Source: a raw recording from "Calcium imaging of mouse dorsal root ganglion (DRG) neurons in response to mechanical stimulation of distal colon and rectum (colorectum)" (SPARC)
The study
The authors remove mouse colorectum with its spinal nerves and T12 to S1 ganglia, keep them in warm Krebs solution, stimulate the colorectum mechanically and chemically, and image ganglion neurons to characterise colorectal afferents and map where they lie.

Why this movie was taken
One of many recordings collected across ganglia and mice; it was not chosen for what it shows and may be uneventful. L2 ganglion, female, 25.9 weeks, saline group. VGLUT2 sensory neurons express GCaMP6f (brighter when calcium rises); widefield. The stimulus, read from the file name, is probably graded distension (steps from 15 to 60 mmHg); onset times are not recorded. Only a small share of the neurons serve the colon. Top: fluorescence as deposited, reduced in size. Bottom: same field, aligned and lightly smoothed, each spot's rise over baseline relative to its surroundings (black none, white 4%). It hides field-wide changes; focus shifts, movement or debris can light it up, and rings or crescents when tissue shifts are probably dust. 175 frames, about 35 s (timed from this mouse's other recordings); one frame in 12 kept, so brief events can be missed. Scale not recorded.

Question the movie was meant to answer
Do any neurons in this ganglion change their calcium signal during the recording, and if so, where and when?

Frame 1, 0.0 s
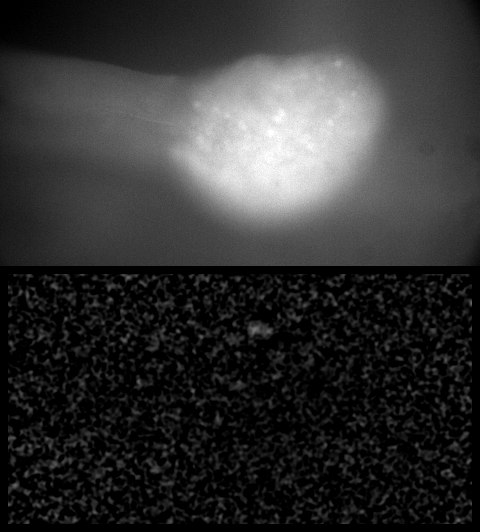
This is an L2 dorsal root ganglion, a cluster of sensory cell bodies whose split axons run outward to peripheral tissues and centrally to the spinal cord. The rounded ganglion glows through GCaMP6f in its VGLUT2 neurons, and a dimmer bundle of axons, spinal nerve or root, leaves one end. In colorectal afferents generally, stretching the gut wall opens mechanically gated channels in the nerve endings. Spikes travel to the ganglion and invade the soma, where voltage-gated channels admit calcium and GCaMP6f brightens. The probable distension series tests which few neurons here serve the colorectum and how much pressure recruits them.

At the start the ganglion looks mostly quiet. A scatter of somata outshines the diffuse glow of out-of-focus neighbours, but resting brightness also reflects indicator level and depth, so it does not show firing. The baseline-relative map holds the same fine noise over ganglion and empty bath, with one exception: a faint patch of one to two percent at the ganglion's margin, on the side with the shallow notch. It might be one or two neurons already carrying raised calcium, but at a steep tissue edge a slight shift or focus change could produce it too. Its later time course should help decide.

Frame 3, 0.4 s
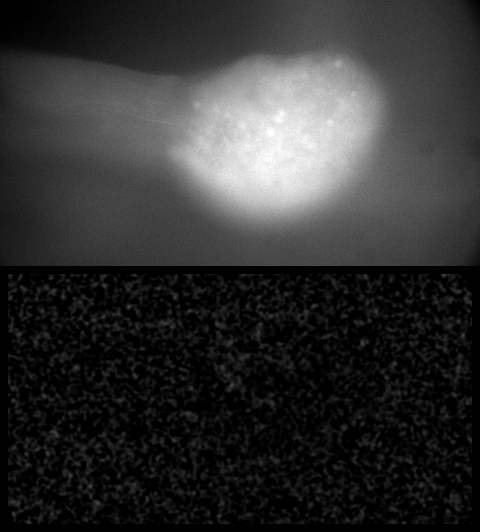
No neuron in the ganglion shows a convincing calcium rise over this interval, and the marginal patch now looks more like tissue movement than firing. The patch was still there at 0.2 s, joined by a fainter one further along the same edge toward the axon bundle, and by 0.4 s both had sunk to about the level of the surrounding noise.

After a spike burst, a large sensory soma has to pump and buffer its calcium back down, and GCaMP6f must then release it, so somatic signals in DRG neurons usually fade over several tenths of a second to seconds. Loss within about 0.2 s is quick for that, though a small transient already ending when recording began remains possible. Two patches strung along the margin fit a slight shift or focus change better, and the somata do look a little softer now. The brighter somata otherwise keep their places and relative brightness, with no sign yet of colorectal afferents being recruited.

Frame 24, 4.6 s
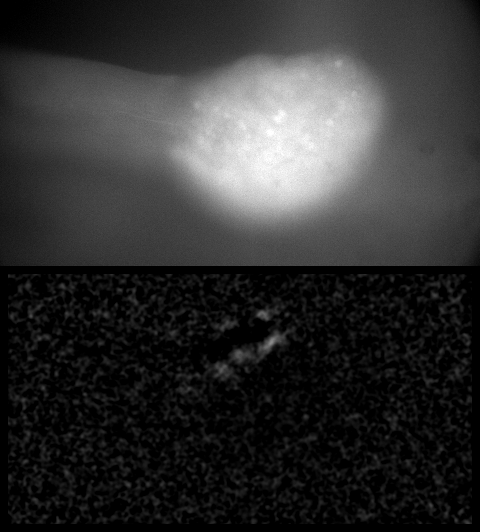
The notch-side shoulder of the ganglion is probably being displaced locally rather than having neurons fire: a long band just inside the margin rises by 1.2 to 1.8 s, fades into noise by 3.2 s, then returns more strongly at 4.6 s, to about two percent. Firing afferents would be expected to light up as separate round somata, each with its own rise and decay. Here a strip several cell bodies long changes together, next to a strip that shows no rise, with fainter patches beyond it at the tissue edge. That paired pattern fits a surface that bends, slides or changes focus at a curved margin. The rest of the ganglion keeps its place to within a few hundredths of a soma's width and its somata stay about as sharp, so the whole ganglion is not visibly tilting.

Bath flow or a tug through the attached nerve could stir the margin this way, though the movie cannot identify the cause. A row of neurons or an axon fascicle active together is possible but less likely. No individual soma stands out, so recruitment of colorectal afferents remains unshown.

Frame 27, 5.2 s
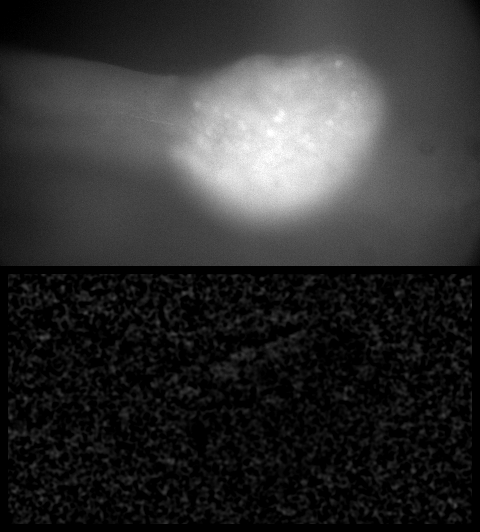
The notch-side margin seems to be settling, and none of the ganglion's neurons shows a separate calcium response. The shoulder band holds nearly steady from 4.6 to 4.8 s, drops sharply by 5.0 s and is only a faint trace at 5.2 s. The patches at the tissue edge fade with it, and the strip between them, which had shown no rise, partly fills back in with ordinary noise. Over the same half second the whole ganglion starts a small drift, about a fortieth of a soma's width.

That shared timing strengthens the movement reading. Neurons differ in how much calcium enters and how fast they clear it, so a row of firing somata would probably fade at different rates, and their clearance would not be expected to restore a dark strip beside them. A displacement or focus change at the curved margin could reverse all these parts within about 0.2 s. The faint remainder suggests an incomplete return, although weak calcium signals beneath it cannot be excluded. Elsewhere the brighter somata show no rise above noise, so recruitment of colorectal afferents is still not seen.

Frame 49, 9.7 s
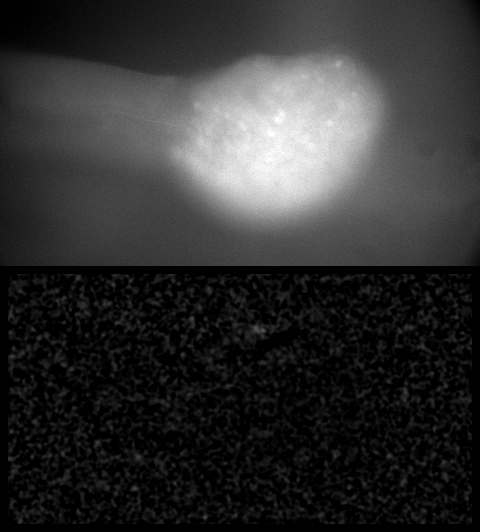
One neuron in the ganglion probably fires briefly in this interval. On the half away from the axon bundle, a compact spot as wide as a soma appears at 5.4 s, peaks at 5.6 to 5.8 s at roughly 1.5% above its surroundings, and sinks into noise by about 6.2 s. The margin is nearly quiet then and the ganglion barely moves, so displacement is a poor explanation. A few spikes admitting calcium through voltage-gated channels would give this rise and decay. In mouse DRG somata, one spike usually lifts GCaMP6f by more than 3%, and recovery takes 1 to 2 s (PMC6513768). This event is smaller and shorter, perhaps because out-of-focus glow dilutes it, and a single faint rise is not proof.

The notch-side margin continues to change on its own. The shoulder band strengthens again by 6.6 to 7.4 s, is nearly gone by 8.2 s, and by 8.9 s is replaced by a small patch nearer the tissue edge, with a strip showing no rise overlapping part of the band's former place at 9.7 s. Local displacement across a steep brightness gradient would produce that exchange, whereas calcium entering one soma would not explain the loss beside it.

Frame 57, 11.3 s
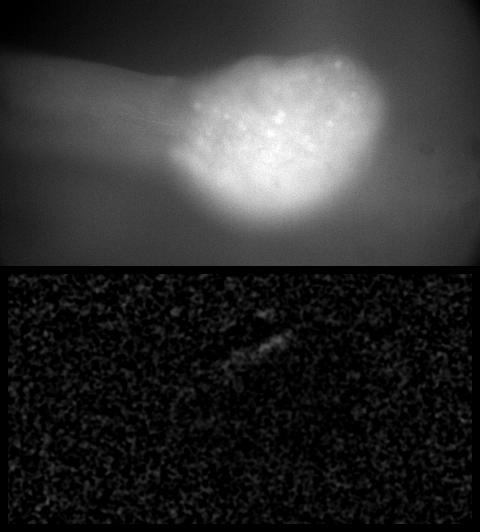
One neuron probably fires here, and it is the same cell that flashed at 5.4 to 6.0 s. In the half of the ganglion away from the axon bundle, a compact spot emerges at 9.9 s, peaks at 10.1 to 10.3 s at about 2.5% over its surroundings, weakens by 10.5 s and is almost gone at 10.7 s. It is as wide as a resting soma and sits in the same place as before. A fast rise and a fade over roughly half a second suit one or a few spikes and the calcium clearance that follows. The ganglion shifts by about a twentieth of a soma's width just beforehand, but it then holds nearly still while the spot rises and fades, and the spot was absent at other moments in nearly the same position. That makes an active neuron the best explanation. Whether it serves the colorectum is unknown, since such a cell could also fire spontaneously or supply another tissue.

The notch-side margin behaves differently. Its patch is gone by 9.9 s; the shoulder band reappears by about 10.1 s and is brightest at 11.1 to 11.3 s, beside a darkened strip with a patch beyond it. A long band returning in the same form fits local displacement better than a row of neurons firing together.

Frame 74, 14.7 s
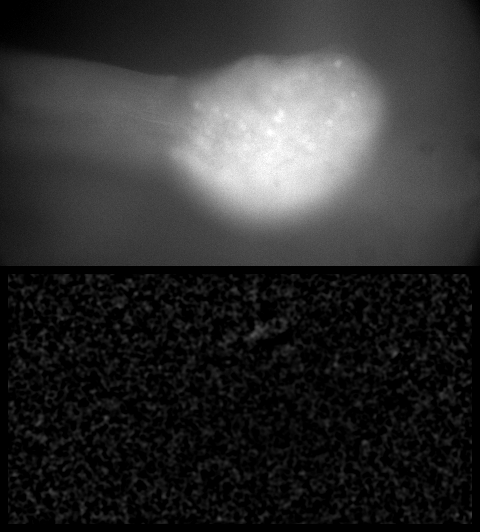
The notch-side margin probably stays displaced for most of this interval and then shifts back, while the neuron that fired at 10.1 s stays silent. The shoulder band dips at 11.9 s, is strongest at 12.5 to 12.9 s, and thins by 14.1 s. By 14.7 s a shorter patch nearer the tissue edge has replaced it, and a strip with no rise lies along part of the band's former place.

This repeats the exchange seen by 8.9 s. Somata can fire repeatedly, but they stay in place and their calcium decays where it entered, so firing would not be expected to move the signal toward the edge and leave a dark strip behind. At about 13.6 s the whole ganglion jumps by roughly a ninth of a soma's width, yet no spot appears at the neuron's place, which further separates its two flashes from motion. The reversals are too irregular, and too sparsely sampled, to tie to the pump, gut contractions or a distension step pulling on the nerve.

Two brief flashes followed by several quiet seconds would suit an afferent giving only a few spikes, though nothing here shows what drove it. Small responses beneath the moving margin could still be masked.

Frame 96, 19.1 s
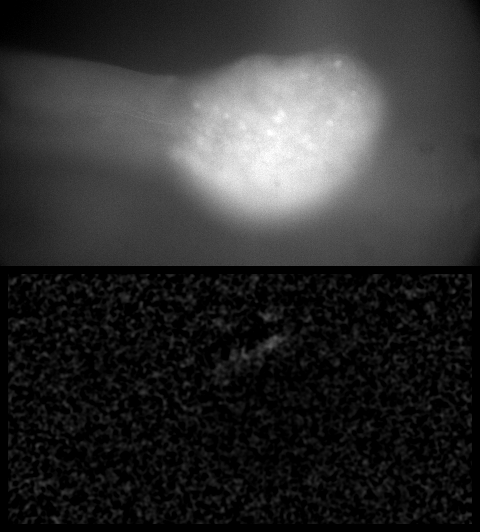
The notch-side margin probably passes through both of its displaced forms here, and the moments in between show no active neurons beneath. The patch near the tissue edge fades by 15.5 s and returns longer at 16.1 s, with a dark strip beside it. By 16.9 s it is gone again, and at 17.7 s the shoulder band takes its place. That band is lost by 18.3 s and back at 19.1 s in nearly the same form.

The near-blank maps at 15.5, 16.9 and 18.3 s are the most informative, because the margin is then unmasked. At 16.9 s the ganglion as a whole is shifted by about a fifteenth of a soma's width from where it was at 15.5 s, yet the margin is equally blank, so the margin's changes are local and do not simply follow the body of the ganglion. Afferents that had fired hard would probably leave some somata fading slowly in these gaps, yet none clearly remains. This weakens the earlier concern about hidden responses, though weak or brief ones could still be missed. The neuron that flashed at 5.6 and 10.1 s does not fire again, and recruitment of colorectal afferents in any number is not seen.

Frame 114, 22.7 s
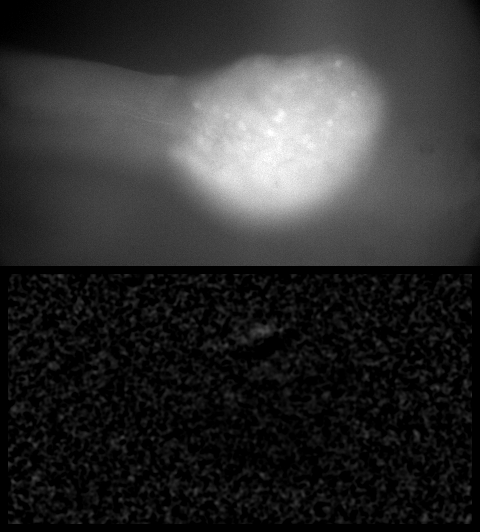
The notch-side margin probably runs through its whole range again, and two faint marks near the axon bundle look more like dust or cell outlines than neurons. The shoulder band and its flanking dark strip peak at about 20.1 to 20.3 s, thin by 21.5 s and are close to noise by 22.1 s. At 22.7 s the patch near the edge takes over, with a dark strip behind it. This is the familiar exchange, so it needs no new firing.

The two marks sit in the half next to the axon bundle. They are faintly present around 19.7 to 20.3 s and hold their places at 21.5 and 22.1 s, when the margin is nearly quiet, before being lost by 22.7 s. Calcium lingering in one or two somata could last that long. However, they barely exceed the noise, the clearer one is flattened rather than round, and a third weak rise on the opposite side of the ganglion follows a similar course. The ganglion also shifts by about a sixteenth of a soma's width near 20.5 s, so edges displaced together are the better explanation. The neuron that flashed at 5.6 and 10.1 s stays quiet, and colorectal recruitment remains unproven.

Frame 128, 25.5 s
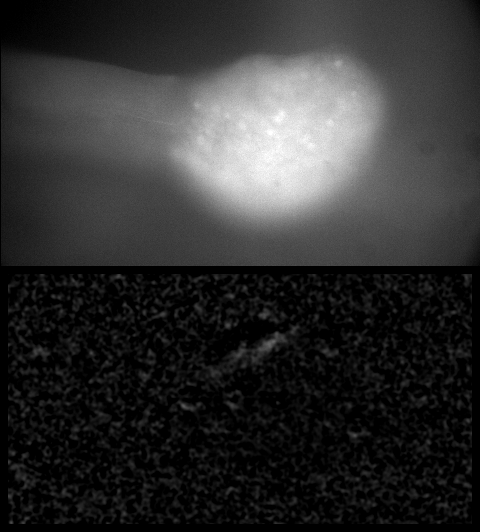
The ganglion probably makes a sideways shift while its margin keeps changing, and this explains the two spots near the axon bundle better than firing does. The marginal patch fades by 23.1 s, and the map stays close to blank through 24.1 s, with no soma showing lingering calcium. At about 24.3 s the whole ganglion slips sideways by roughly a twentieth of a soma's width, and by 24.5 s the patch and its dark strip return together with two thin crescents in the axon-side half, where the earlier spots lay. A third crescent of similar form appears across the ganglion, over a faint disc that is probably dust.

By 25.5 s the shoulder band has replaced the patch and the sideways slip has reversed, yet the crescents hold their places. This persistence separates them from the margin and would suit slowly clearing calcium. However, a filled soma should brighten as a rounded spot, whereas crescents appearing together on both sides of the ganglion fit dust or cell edges displaced by a shift. Two afferents recruited at once remain possible, but their shape and their matching partner make that unlikely, and colorectal recruitment is still unproven.

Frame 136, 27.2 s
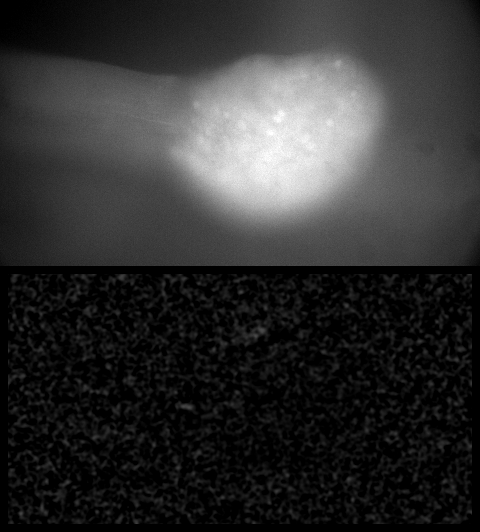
The notch-side margin is probably easing back from its displacement, and the two marks near the axon bundle now look even less like firing neurons. The shoulder band is strongest at 25.7 s, shortens by 26.1 s and is nearly gone at 27.0 s; a faint patch nearer the edge follows at 27.2 s, the usual exchange.

At 25.7 s the mark farther from the axons closes into a ring with a dark middle, then breaks up by 26.1 s. GCaMP6f is largely kept out of the nucleus, so an active soma can look hollow in thin optical sections, but widefield blur should mostly fill it in. A ring much wider than a soma, seen while a similar crescent glows across the ganglion, better suits dust displaced relative to the tissue.

The mark nearer the axons outlasts it, still faint and flattened at 27.2 s. Slow calcium clearance in one neuron could do that, but without a rounded rise and smooth decay it is not evidence of recruitment.

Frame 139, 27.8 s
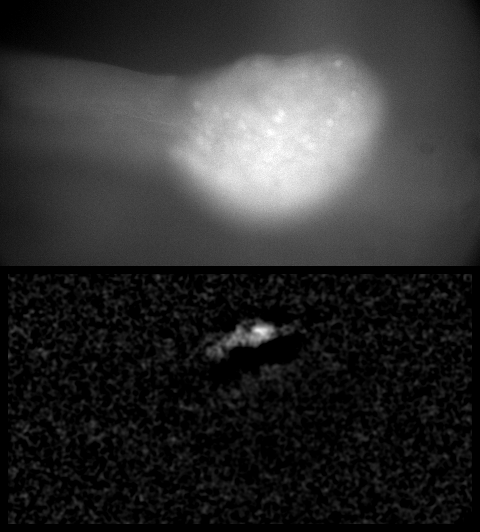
The notch-side margin is probably deforming further than in earlier swings, rather than recruiting afferents. The patch at the margin grows steadily from a trace at 27.2 s to its strongest and longest form so far at 27.8 s, reaching 3 to 4% on the map. The rest of the ganglion stays where it was to within about a fiftieth of a soma's width, so the change is confined to this stretch of margin.

Sustained firing could make calcium climb over half a second like this, and the bright core is compact enough to be one or a few somata. However, the strip beside it darkens in step. In the deposited fluorescence the strip loses as much light, about 5% at its deepest, as the core gains, and a weak band appears on the strip's inner side. Calcium entry would not cause that paired loss, whereas a shifting, uneven tissue surface, or something passing over it, could. A neuron at the core would gain support if it stayed bright after the strip refilled.

The flattened mark near the axons weakens to near noise by 27.6 s, without the smooth decay expected of a clearing soma.

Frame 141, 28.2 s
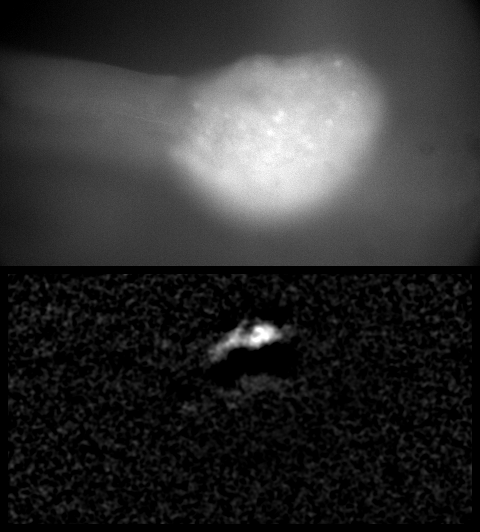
The notch-side margin probably deforms still further, passing the extreme seen at 27.8 s, and the afferents still show no separable response. The marginal patch climbs through 28.0 s and by 28.2 s reaches the 4% limit of the map at its core; in the deposited fluorescence the true peak is about 7%, beside a loss of about 6% in the strip. The dark strip deepens inward and the weak band on its inner side becomes clearer. Fine structure along this margin becomes slightly crisper while the ganglion as a whole stays in place, so the surface here is probably changing shape or coming into better focus.

The core also changes form, from a compact spot into a curved body around a small dimmer notch. One soma with an indicator-poor nucleus, or two or three somata firing together, could look like that, and calcium building up during sustained firing could rise this fast. However, the core grows in step with an equal loss beside it, so displacement of an uneven edge remains the better explanation. Whether it outlasts the strip's refilling is still the deciding test.

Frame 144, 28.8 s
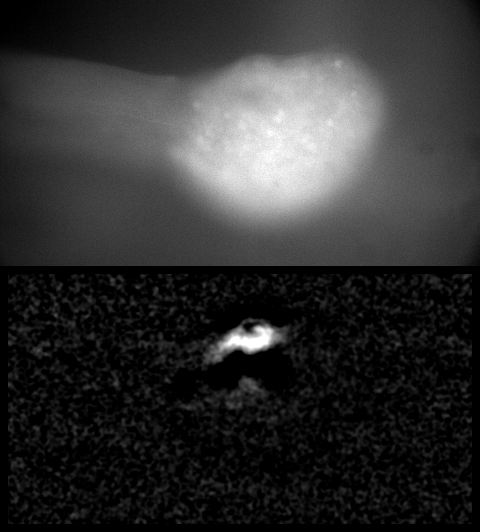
The notch-side margin probably keeps deforming, with no soma separating itself as an active afferent. The marginal signal barely changes to 28.4 s, then spreads along the edge toward the axon bundle, so that by 28.8 s a stretch several somata long sits at the map's limit. Sustained firing in a cluster could let calcium climb this slowly, but it should fill rounded cell bodies, not one continuous curved body.

The notch has deepened into a dark hollow under a thin arc at the outer edge, which suits a displaced tissue contour better than the indicator-poor nucleus suggested earlier. On the inner side the weak band contracts into a small patch, probably part of the same distortion.

The dark strip is a real loss of light and not only a shadow of the map's comparison with surroundings. In the deposited fluorescence it falls by up to about 7% while the bright body gains nearly 10%. Light is being redistributed across the margin, which a moving or reshaped surface does and calcium entry does not. Calcium in a soma within the bright body could still add to it.

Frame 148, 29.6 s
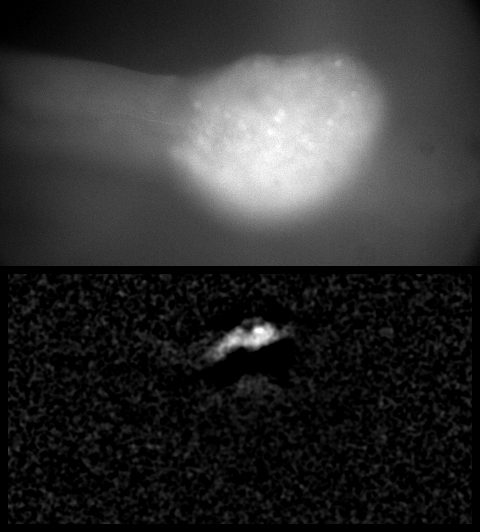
The notch-side margin has probably passed its largest deformation and begun to ease back, still without a clearly active afferent. The marginal signal changes little from 28.8 to 29.2 s, then fades along most of its length by 29.6 s. The hollow near the outer edge partly fills, and the small inner patch fades into a diffuse haze. At 29.4 s the whole ganglion also lurches by less than a tenth of a soma's width, then back past its start by 29.6 s, so a real mechanical disturbance reaches the tissue. One returning contour would explain the margin's changes together. Calcium clearance in a cluster of somata could also dim the signal over about 0.4 s, so the speed alone does not decide.

A compact spot beside the hollow, on the side away from the axon bundle, is now the main part still at the map's limit. A soma visible at rest lies there, so it could be a cell holding calcium longer than its neighbours. However, it formed part of the earlier curved body, and the dark strip remains wide, so an uneven edge still out of place is at least as likely. The test of outlasting the strip is not yet met.

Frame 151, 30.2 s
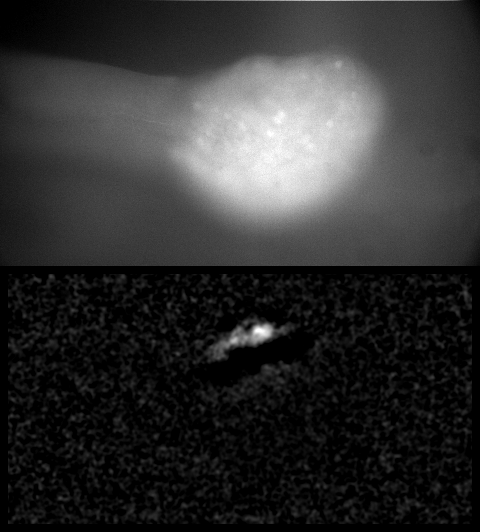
The notch-side margin is probably still easing back from its large deformation, while one compact spot there persists as a possible active neuron. The marginal signal thins on the side toward the axon bundle, yet the spot beside the hollow stays near the map's limit through 30.2 s, and the signal around it tightens into a more rounded body. Its bright core is about as wide as one of the brighter somata and lies on a soma visible at rest, so slow calcium clearance in a single afferent, perhaps blurred by overlying tissue, would fit.

Even so, the rest of the pattern behaves like displaced tissue. The dark strip narrows beneath the spot but lengthens away from the axons, and the inner haze extends the same way, so the surface is probably twisting as well as relaxing. At 29.8 s the whole ganglion lurches once more, by about an eighth of a soma's width, and stays close to this new position. Firing in one soma would not explain these rearrangements. The strip has not refilled, so colorectal recruitment at this margin remains unproven.

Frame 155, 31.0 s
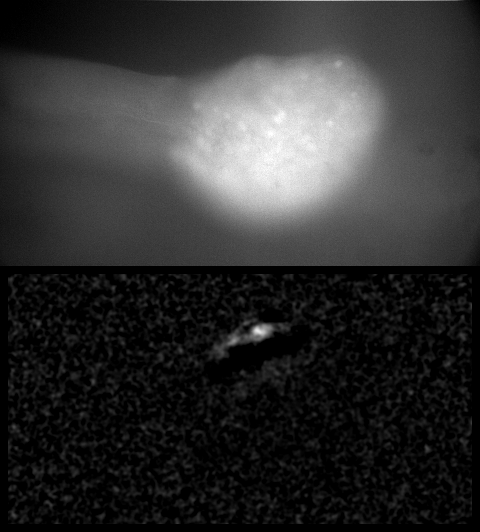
The notch-side margin probably continues to relax slowly, and the candidate neuron there dims along with the tissue around it. The marginal signal holds nearly steady to 30.6 s, then thins and fades on both sides of the compact spot by 31.0 s. The spot keeps its place and slips only slightly below the map's limit. Somata look slightly crisper by then, as expected if focus is returning after the lurches near 29.5 s.

A single afferent clearing calcium could fade in place like this, since GCaMP6f signals in mouse DRG somata usually take 1 to 2 s to recover (PMC6513768). But the spot and its neighbours weaken over the same 0.4 s, which a shared contour easing back explains more simply. The dark strip remains wide, and a dark zone also opens on the outer side of the spot, so the margin is still distorted. The spot therefore has not outlasted the displacement, and colorectal recruitment at this margin stays unproven.

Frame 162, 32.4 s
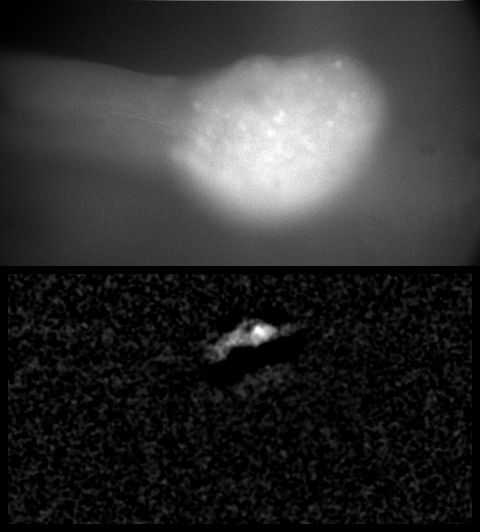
The notch-side margin has probably stopped relaxing and deformed partway back into its edge-bright form, so the slow return seen at 31.0 s was only partial. The marginal signal changes little until 31.4 s, is clearly fuller by 31.8 s, and by 32.4 s is broader along its whole length toward the axon bundle. The compact spot returns to the map's limit in the same place. Meanwhile the ganglion as a whole creeps slowly back toward its earlier position, so its movement and the margin's do not match.

A single afferent firing again could re-brighten its soma this way, and its fixed position keeps it a candidate. However, its neighbours rise with it, the hollow beside it persists, and the dark zone on its outer side lengthens along the edge, all of which suit a displaced contour better. This state has now lasted about 5 s without swinging back to the shoulder band, longer than before. A sustained pull or slow drift might hold it there, but so could prolonged firing during a distension step, so recruitment remains unproven.

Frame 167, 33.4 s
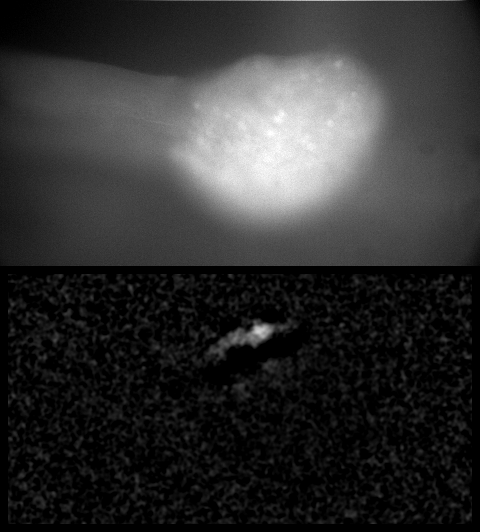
The notch-side margin is probably easing back again, and the candidate neuron fades with its surroundings a second time. The marginal signal holds near its fullest at 32.6 s, then declines gradually to 33.4 s. The compact spot drops clearly below the map's limit, the stretch toward the axon bundle thins, and the arc closing the hollow largely disappears. The haze on the inner side of the dark strip weakens and breaks up over the same second.

Calcium clearance in one afferent over about a second would be ordinary for a DRG soma, and the spot stays close to its earlier place. But the core blurs into a broader body instead of dimming as a fixed round soma. The resting soma that lies there hardly loses contrast with its immediate surroundings while the margin dims, so most of the fading belongs to the tissue around it. The parallel fading of spot, arc and inner haze fits a relaxing contour better. The dark strip remains wide, so the return is incomplete and the test of outlasting it is still unmet. Colorectal recruitment at this margin stays unproven.

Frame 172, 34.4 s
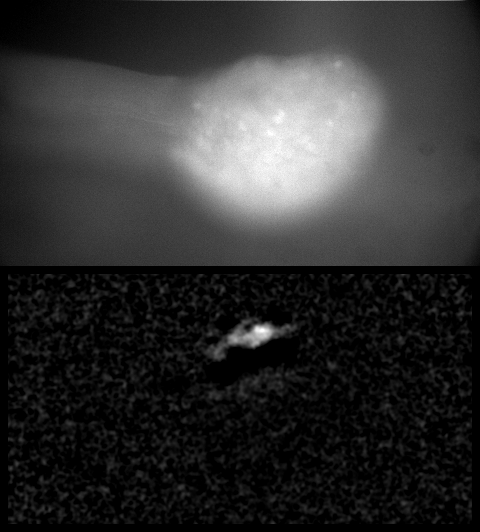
The notch-side margin has probably deformed into its edge-bright form once more, and the candidate neuron there has again brightened along with the tissue around it. The marginal signal stays low until about 33.8 s, then fills out by 34.4 s. The compact spot regains the map's limit in its old place, the arc closes around the hollow again, and the haze inside the dark strip draws into a faint band running parallel to it.

Renewed spiking in one afferent could refill its soma with calcium over half a second, and the fixed position still allows that. Spiking would not readily rebuild the arc, hollow and inner band in the same arrangement, whereas a contour returning to the same form would. The somata also look slightly softer at 34.4 s, which suits a brief focus change or shake.

The spot has never stayed bright while the strip refilled. No neuron at this margin has shown a calcium response separable from movement, though a small one cannot be excluded. The two brief flashes at 5.6 and 10.1 s, in the quieter half of the ganglion, remain the clearest sign of an active neuron.

